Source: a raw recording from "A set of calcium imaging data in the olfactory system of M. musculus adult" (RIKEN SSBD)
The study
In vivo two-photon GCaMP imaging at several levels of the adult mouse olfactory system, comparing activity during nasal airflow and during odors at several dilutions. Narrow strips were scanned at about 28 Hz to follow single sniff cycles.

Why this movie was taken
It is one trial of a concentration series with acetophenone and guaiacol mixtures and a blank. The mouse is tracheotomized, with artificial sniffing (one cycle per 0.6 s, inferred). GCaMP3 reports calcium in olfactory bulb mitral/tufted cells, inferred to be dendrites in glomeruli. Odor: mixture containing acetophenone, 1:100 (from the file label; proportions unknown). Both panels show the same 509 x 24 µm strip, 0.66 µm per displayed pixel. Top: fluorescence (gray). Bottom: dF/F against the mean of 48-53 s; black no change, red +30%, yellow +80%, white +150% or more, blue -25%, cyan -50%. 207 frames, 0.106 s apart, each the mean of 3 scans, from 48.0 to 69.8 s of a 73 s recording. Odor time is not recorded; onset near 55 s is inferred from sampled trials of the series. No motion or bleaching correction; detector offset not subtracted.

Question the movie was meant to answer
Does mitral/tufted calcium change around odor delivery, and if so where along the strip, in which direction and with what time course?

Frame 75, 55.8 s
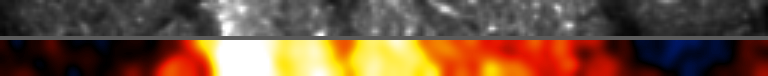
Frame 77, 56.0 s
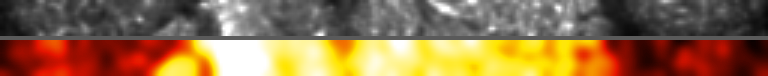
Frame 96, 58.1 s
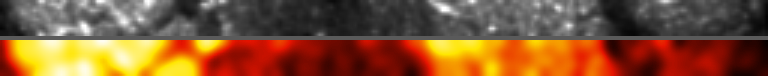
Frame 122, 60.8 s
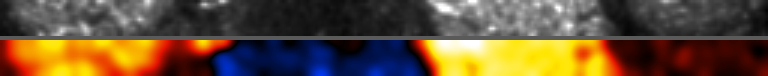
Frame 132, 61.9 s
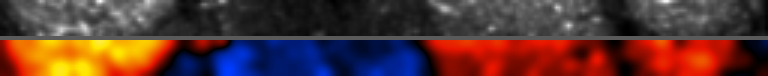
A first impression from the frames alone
The two earliest and strongest units switch from strong excitation to suppression and lose their sniff rhythm while neighbours keep responding. Seen: both units hold about +100% or more until about 57.1 s, fall below +20% by 58.1 s and sit below baseline from about 59 s with almost no 0.6 s pulsing. The late neuropil across the slanted border and the near end still pulse strongly, so odor is probably still present. Established: strong odor can drive sensory axons into adaptation or depolarization block, and periglomerular and granule cells inhibit mitral/tufted cells. Inference: losing the airflow rhythm as well as the odor response suggests failed sensory input rather than simple adaptation to odor; strong local inhibition could look the same.

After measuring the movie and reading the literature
Strongest odor inputs shut down at high concentration
In one mouse's smell center, the two patches that responded first and most strongly to a strong odor mixture went quiet within about three seconds and lost most of their breathing-like rhythm while neighbors kept responding; one of them did the same with a second strong mixture, and with two weaker mixtures it only declined partly and became active again after the odor ended.

The cause of this event cannot be tested with these movies: sensory axons were not imaged, no drugs were used, and each dilution has one trial in one mouse. One measurement also speaks against the simplest story: rhythm loss after odor is not confined to units that collapsed.

What is seen is solid. Two adjoining units of olfactory bulb neuropil, probably glomeruli, respond first and most strongly to the 1:100 acetophenone mixture. They fall from about +115% at 56.5 s to +16-22% at 58.1 s and to about baseline from 59 s. Their sniff-rate rhythm drops to 16-20% of its pre-odor size, small but above noise, while neuropil across the slanted border pulses at five times its own baseline. Sharp unit borders, small drift and little saturation rule out an artefact; averaging three scans acts equally on all units. Because the blank also drifts 6-9% below baseline, failed excitation describes the event better than suppression.

Counted over 23 responding unit-trials, such a collapse with rhythm loss during odor occurs in three: both units at acetophenone 1:100, and the first unit at guaiacol 1:300. It is absent in the blank. In the first unit, decline is slower in both 1:900 trials and rhythm persists. After the odor this unit, alone among six, dips to near baseline and revives to about +100% with a rhythm near five times baseline in both trials. After stronger odor it recovers only slightly, from about 68 s.

The dependence on dilution and the delayed recovery fit overload of sensory neurons by adaptation or block, relieved as odor washes out (about 55%). Against it, post-odor rhythm loss occurs in 9 of 23 unit-trials, 6 of them without a combined collapse. A third small unit collapses at 1:100 with its rhythm intact, and the far unit bursts at odor offset without having responded. These observations leave inhibition (about 35%) and true OFF responses open. Dilution is also confounded with odor name.

The nearest paper opened shows glutamate drive to mitral/tufted dendrites becoming strongly adapting at higher concentration, with calcium following it. Habituation has been traced to the periphery, and fast peripheral adaptation to strong odor is credited to Lecoq and colleagues, whose paper could not be opened. A 2025 preprint favors inhibition for non-monotonic responses. The collapse is therefore a new case of a known kind; the airflow-rhythm loss and the revival were not found in the passages read. The probable source paper was unavailable and may plot these traces in Figure 6 or S6. Sensory axon imaging in the same units during collapse and washout would settle the cause.

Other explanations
1. Inhibition within or between glomeruli, including presynaptic inhibition of sensory terminals: about 35% as main cause. For: strong non-monotonic drops in sensitive mitral/tufted glomeruli are modeled by inhibition in PMC11908152; post-odor rhythm loss in non-collapsed units fits a general after-suppression. Against: the u1 and u2 silence outlasts the neighbors' activity; PMC8059884 found suppressed calcium nearly always with suppressed glutamate. Presynaptic inhibition would also cut glutamate, so it is not excluded.
2. Block in mitral/tufted dendrites themselves: about 7%. Calcium would be expected to stay high (inference); untested.
3. The revival at 1:900 as a true OFF or post-inhibitory response: open. For: the far unit bursts after odor offset in Acp 1:900 without an odor response. Against: the u1 revival lasts more than 7 s and pulses with each sniff.
4. Artefact (focus, motion, bleaching, display, averaging): under 2%.
5. Odor delivery failing mid-trial: excluded by late neuropil pulsing to about 61.5 s.
6. Valve or airflow change alone: the blank shows brief near-end transients and small rises in u1 and u2, no collapse.

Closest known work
Nearest opened: PMC8059884. Same: glutamate drive to mitral/tufted dendrites follows each inhalation at low concentration and becomes highly adapting at higher concentration in many glomeruli, with matching calcium. Left as new, in the passages read: near-loss of the pre-odor airflow rhythm during odor (3 unit-trials) and revival after weaker odor (2 trials, one unit).
PMC6666444 (Lecoq 2009; tried, not available; seen only as cited in PMC4585128): fast peripheral adaptation of glomerular responses to strong odor in rats; probably the closest result overall, details unchecked.
PMC4585128 (opened): habituation after 30 s odor is peripheral; slower, moderate odor, fairly uniform across glomeruli.
PMC11908152 (opened): non-monotonic mitral/tufted glomeruli attributed to inhibition; the authors say the drop is not rapid adaptation.
PMC3578271 (opened): OFF responses in juxtaglomerular neurons; transient, single cells.
PMC7378796 (opened): sniff-locking; background only.

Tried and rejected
Tests the mechanism needs and that cannot be run here: sensory axon or glutamate imaging in the same units, receptor blockers, repeats at fixed dose, randomized trial order, measured odor concentration.
Tests run: unit-by-trial count, column-level map and off-frequency null; drift, repeats and saturation.
Could processing have made it? No: averaging 3 scans (0.106 s) barely damps a 0.6 s cycle and acts equally on all units, and neighbors in the same frames pulse strongly. The dF/F baseline sets only the zero line. The excerpt ends at 69.8 of 73 s, so full recovery is cut off. Unsubtracted offset and per-movie display contrast limit absolute sizes.
Rejected: loss of rhythm as a specific sign of failed input (6 of 9 post-odor losses lack collapse); complete loss of rhythm; dimming alone, since the mean falls far less than the amplitude; the below-baseline level as proof of inhibition; gray-panel dF/F as absolute size. Searches for sensory block and post-odor rebound gave no direct match.

